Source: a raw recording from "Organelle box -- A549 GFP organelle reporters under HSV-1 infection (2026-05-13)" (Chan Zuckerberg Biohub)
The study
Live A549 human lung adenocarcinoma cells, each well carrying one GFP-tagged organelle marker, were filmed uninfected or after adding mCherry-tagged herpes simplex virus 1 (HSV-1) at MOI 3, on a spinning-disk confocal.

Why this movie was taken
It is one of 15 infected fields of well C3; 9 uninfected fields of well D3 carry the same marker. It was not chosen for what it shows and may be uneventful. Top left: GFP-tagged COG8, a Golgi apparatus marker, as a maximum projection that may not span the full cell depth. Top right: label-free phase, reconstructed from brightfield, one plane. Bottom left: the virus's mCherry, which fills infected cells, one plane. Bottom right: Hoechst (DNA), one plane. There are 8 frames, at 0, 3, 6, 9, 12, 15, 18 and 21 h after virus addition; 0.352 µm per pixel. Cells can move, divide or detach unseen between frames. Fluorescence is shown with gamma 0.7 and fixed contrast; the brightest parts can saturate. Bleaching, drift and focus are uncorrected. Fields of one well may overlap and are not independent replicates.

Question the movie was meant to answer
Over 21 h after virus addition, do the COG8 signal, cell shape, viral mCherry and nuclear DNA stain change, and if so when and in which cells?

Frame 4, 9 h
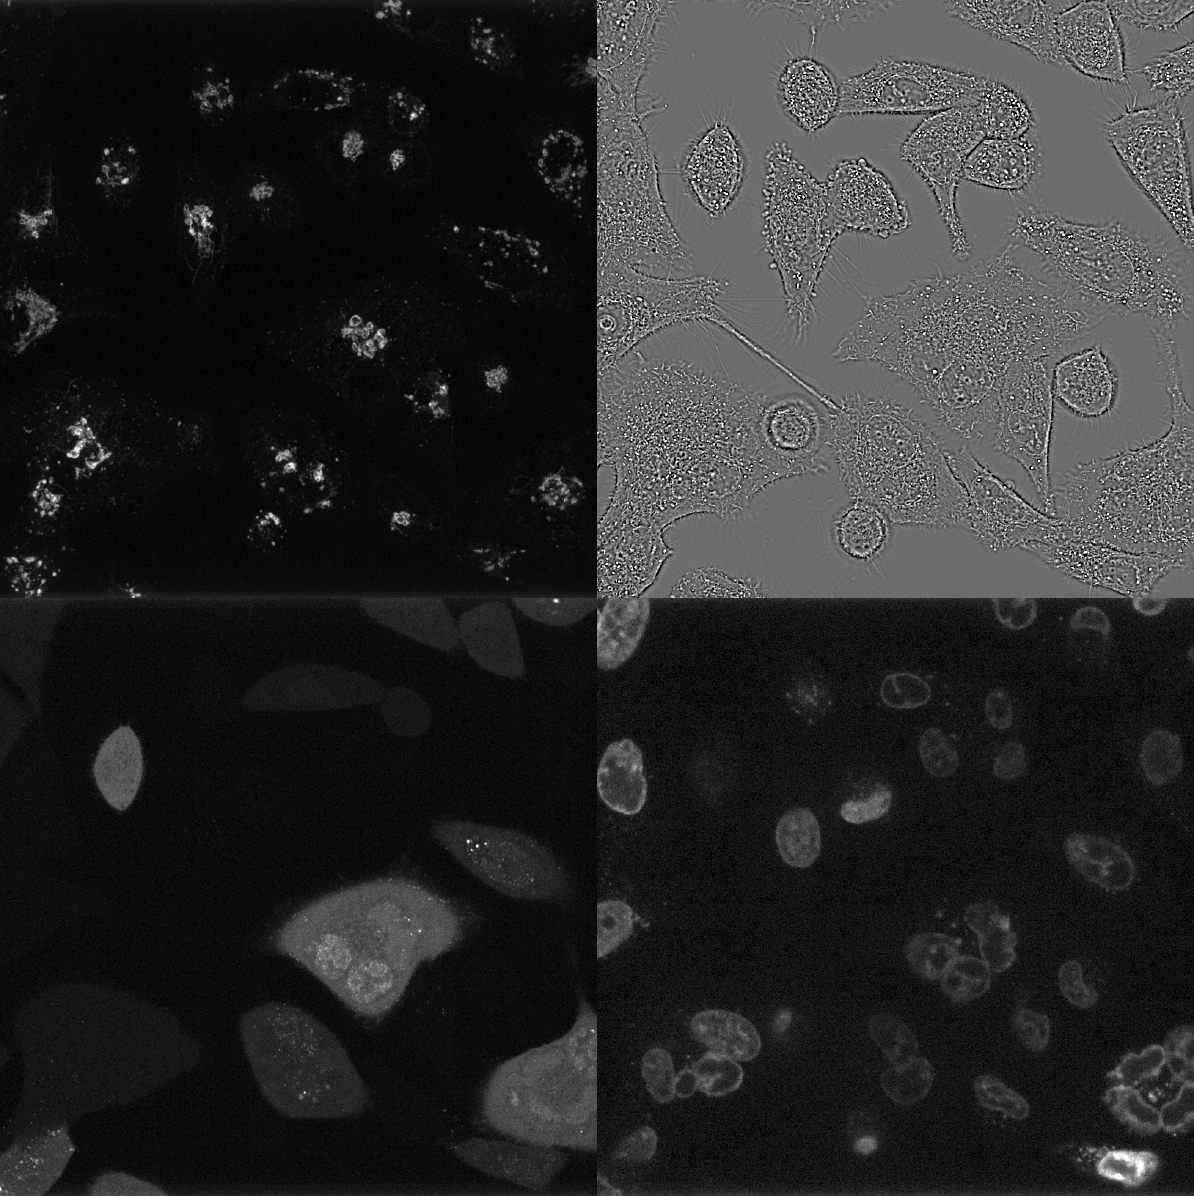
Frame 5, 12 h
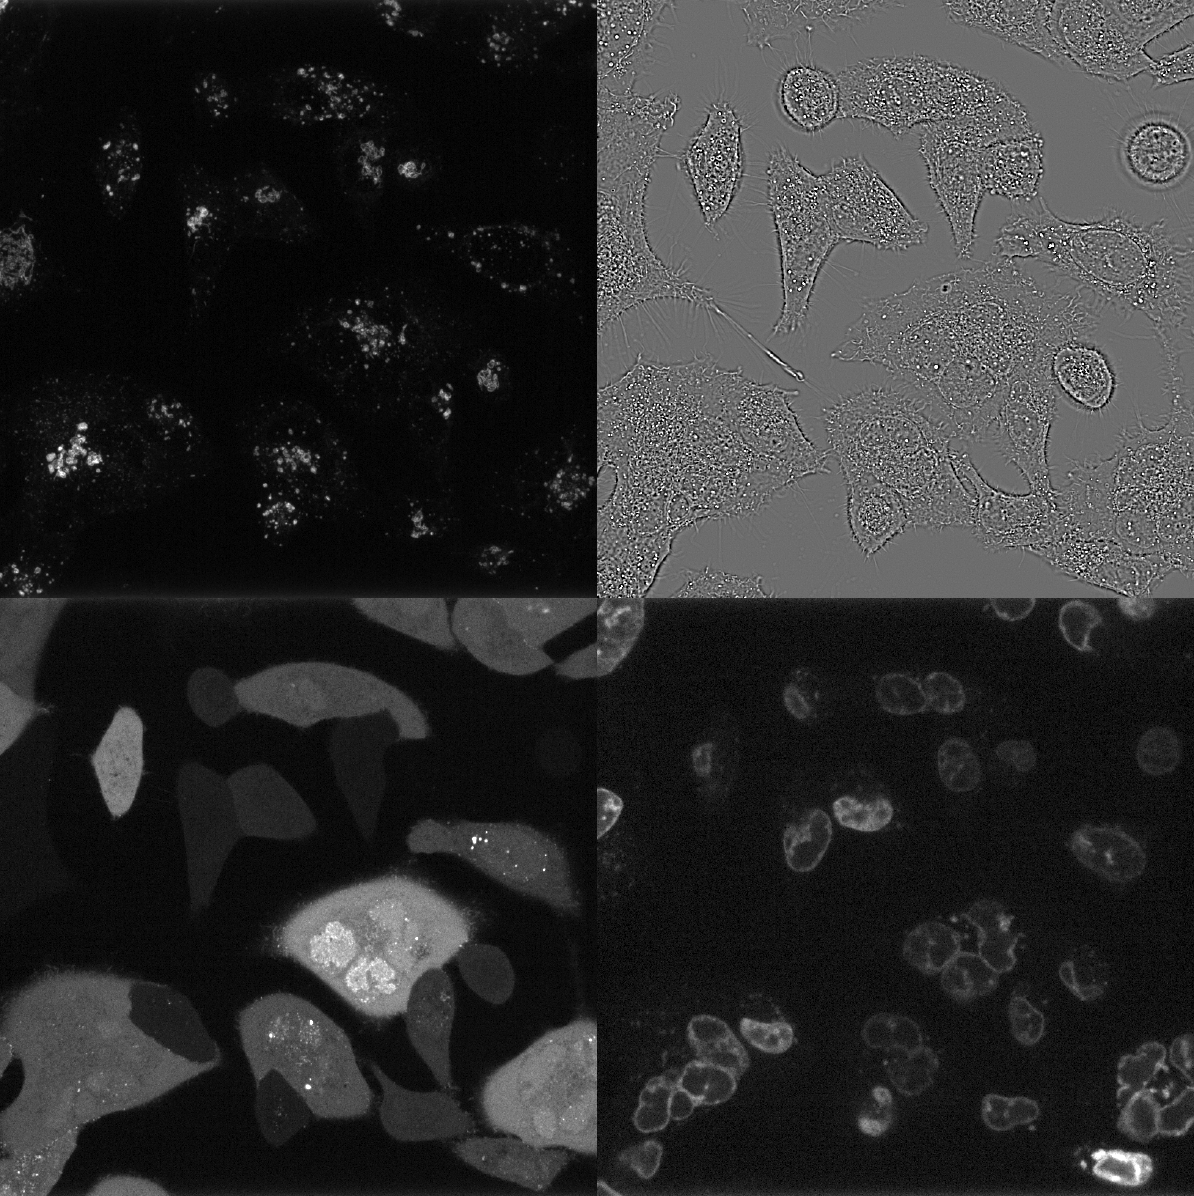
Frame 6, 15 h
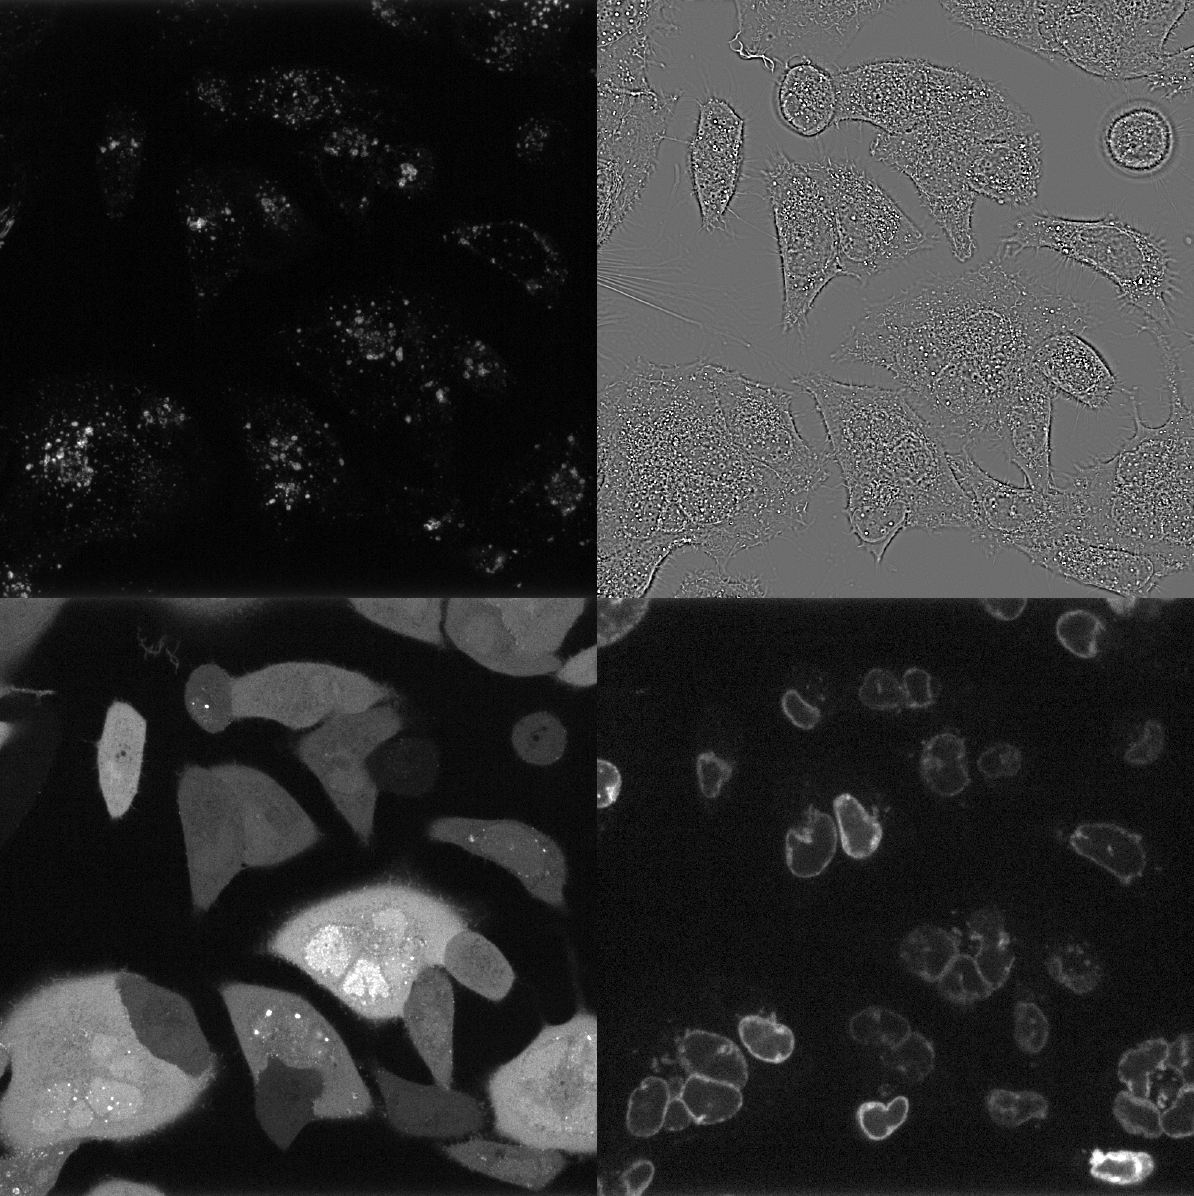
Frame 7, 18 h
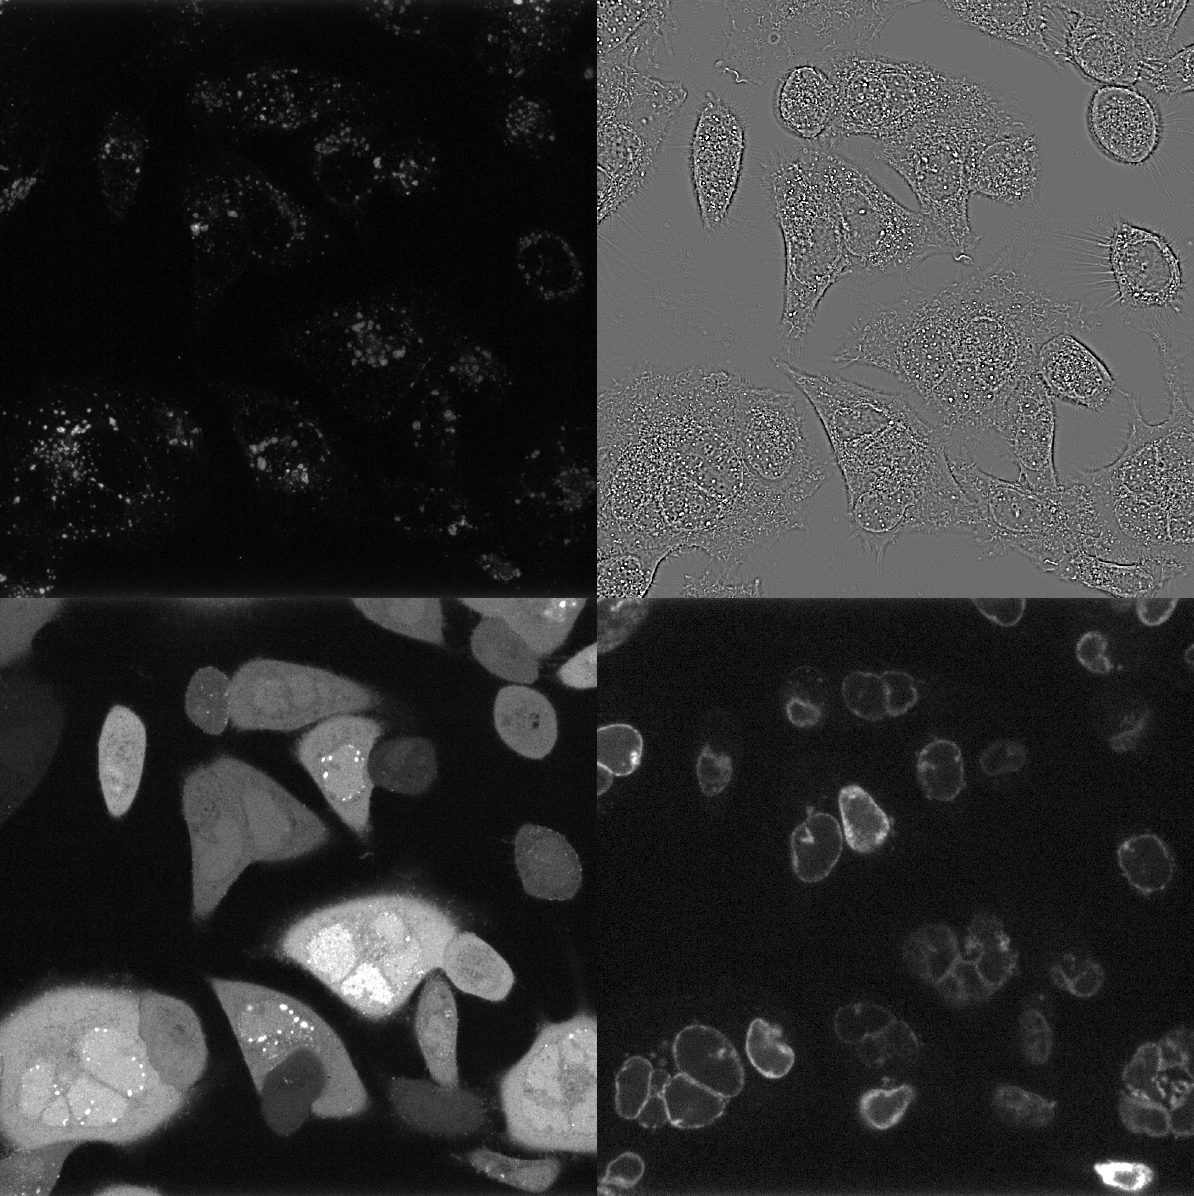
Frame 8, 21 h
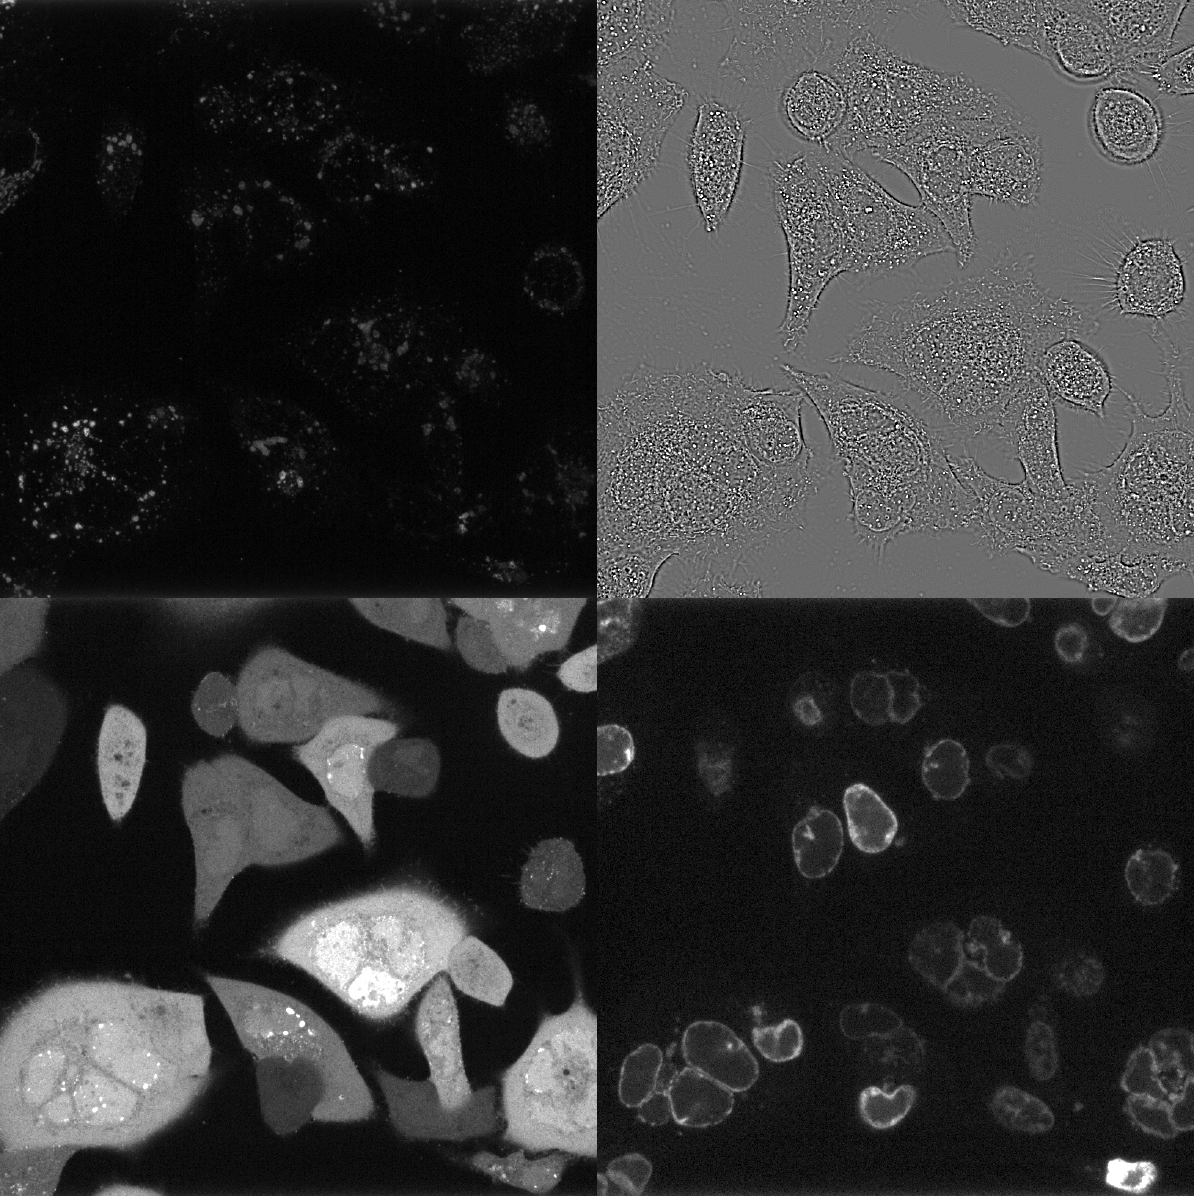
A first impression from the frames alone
Delayed fusion of a dim cell into a syncytium after hours of stable contact, with cytoplasm mixing before nuclei or Golgi remnants. Frames: the mCherry step between the two cells is sharp at 12 and 15 h, smaller but still present at 18 h, and gone at 21 h, while the acquired nucleus and its COG8 dots stay beside the former border. Established: HSV-1 glycoproteins can fuse cells, and syncytial strains do so widely. Inference: contact is not the limiting step; the dim cell may need to reach its own expression threshold first, because it brightened at 18 h before the border vanished. Alternatively, a very narrow pore opened before 18 h and leaked slowly, so the 18 h brightening would be early mixing rather than its own expression.

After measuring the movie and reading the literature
Late-glowing infected cell may only mimic fusion
One dim infected cell beside a giant multinucleated cell nearly caught up with it in viral red fluorescence by 21 h, but a faint dark line remains where the border was, and one similar cell in another field caught up without fusing, so fusion is not shown and not ruled out.

Neighbouring HSV-1-infected cells sometimes fuse into syncytia. The first reader saw one dim cell lose its mCherry border with a lower-left syncytium by 21 h and inferred delayed fusion, cytoplasm mixing before nuclei or Golgi. The tests that would decide this (membrane label, mCherry z-stack, bleaching) cannot be run here.

The brightness part holds for this one cell. With display gamma undone it had 0.20, 0.32, 0.63 and 0.89 of the syncytium's mCherry at 12, 15, 18 and 21 h, with a sharp edge through 18 h.

Loss of the border is not established. At 21 h a thin dark line remains, heading to an outer notch. Its 12.7 % dip exceeds all 953 overlapping placements in open syncytial cytoplasm (maximum 11.5 %), while two intact borders of one unfused matched cell dip 15 and 19 %. Against this, the line runs between two nuclei, and 10 of 225 balanced perinuclear arcs dip as much, so a perinuclear dim zone is not excluded. It was picked after viewing and has a gap. The remaining step on the nucleus-free stretch is 11.6 %, between the 95th and 99th percentiles of its null.

One cell in field_C_3_12 gives the key comparison. Enclosed by brighter cells, it brightened 13, 33, 57, 72 from 12 to 21 h, much like the main cell (14, 31, 48) one frame earlier. At 18 h it roughly matched adjoining strips; at 21 h it was brighter and sharply bounded. Equal brightness therefore need not mean fusion. By eye I saw no clear border loss in three other infected fields of the same well; contacts were not counted. One uninfected field had no mCherry.

The simplest account is that this cell began viral expression about one frame later and caught up as the syncytium levelled off (about 65 %, inference). Staggered HSV-1 mCherry onset of more than 3 h is published (PMC5671993), as is Golgi fragmentation in infected cells (PMC7948757). Then the nucleus and COG8 dots staying in place need no ordered mixing. At 9 h phase shows a rounded cell at this position, so the contact was not simply stable.

Fusion or a pore remains possible (about 28 %). mCherry is a single plane, so depth overlap could blur or mimic a border; the COG8 projection cannot place dots in depth; 3 h sampling hides the event itself. No paper comes with the record. What remains is a caution: matched reporter brightness between touching infected cells does not by itself show fusion.

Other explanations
1. Fusion between 18 and 21 h, the line being a perinuclear zone or membrane remnant (about 22 %). For: near-equal brightness; gap in the line; borderline second null. Against: no jump in brightening; a weak step may remain.
2. A narrow pore leaking since before 18 h (about 6 %). For: the ratio rises smoothly. Against: a cell that did not fuse shows a similar rise. The flat dim side at 18 h does not decide it, because diffusion inside the cell is fast.
3. Overlap of two cells in depth (about 7 %; may add to the main explanation). For: a rounded cell over the position at 9 h. Against: sharp border at 12-18 h. No mCherry stack is available.
4. Display gamma, saturation, drift or duplicated frames: rejected for the measured patches.
The first reader's idea that the cell must reach its own expression threshold before fusing is untested.

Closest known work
Nearest: PMC5671993 (opened at passages): time-lapse of HSV-1 expressing mCherry; onset differs by more than 3 h between cells at MOI 5 and stays variable at MOI 20. Same: staggered onset, the explanation favoured here. Differs: first 10 h; contact with syncytia is not treated in the passages read.
PMC5962101 (opened at passages): says cell fusion is rare in HSV-1 infection; syncytia arise with certain mutations or salubrinal; fixed cells. Differs: no live timing of one cell joining.
PMC7948757 (opened at passages): reporter HSV-1; asynchronous progression and Golgi fragmentation. Differs: no mixing test in the passages read.
PMC10901367 (search abstract only): heterogeneous HSV-1 expression kinetics in single cells.
Left as new: nothing general; only one example that a cytosolic viral reporter can match between unfused neighbours.

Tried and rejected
Automatic dim-cell mask included the syncytium rim; replaced by hand-drawn regions. Free shortest-path tracer left the cells; numbers discarded, replaced by a corridor-limited tracer. Two neighbour patches in field_C_3_12 fell off the cell at 12 and 18 h (near 0) and were ignored; another neighbour patch at 18 h read 40.5 against 56.8 for the cell, so the 18 h match is with the adjoining strips (55-60), not every patch. The first null used only open cytoplasm and flattered the line; the perinuclear null was added and weakened it. Fusion rates were not counted.

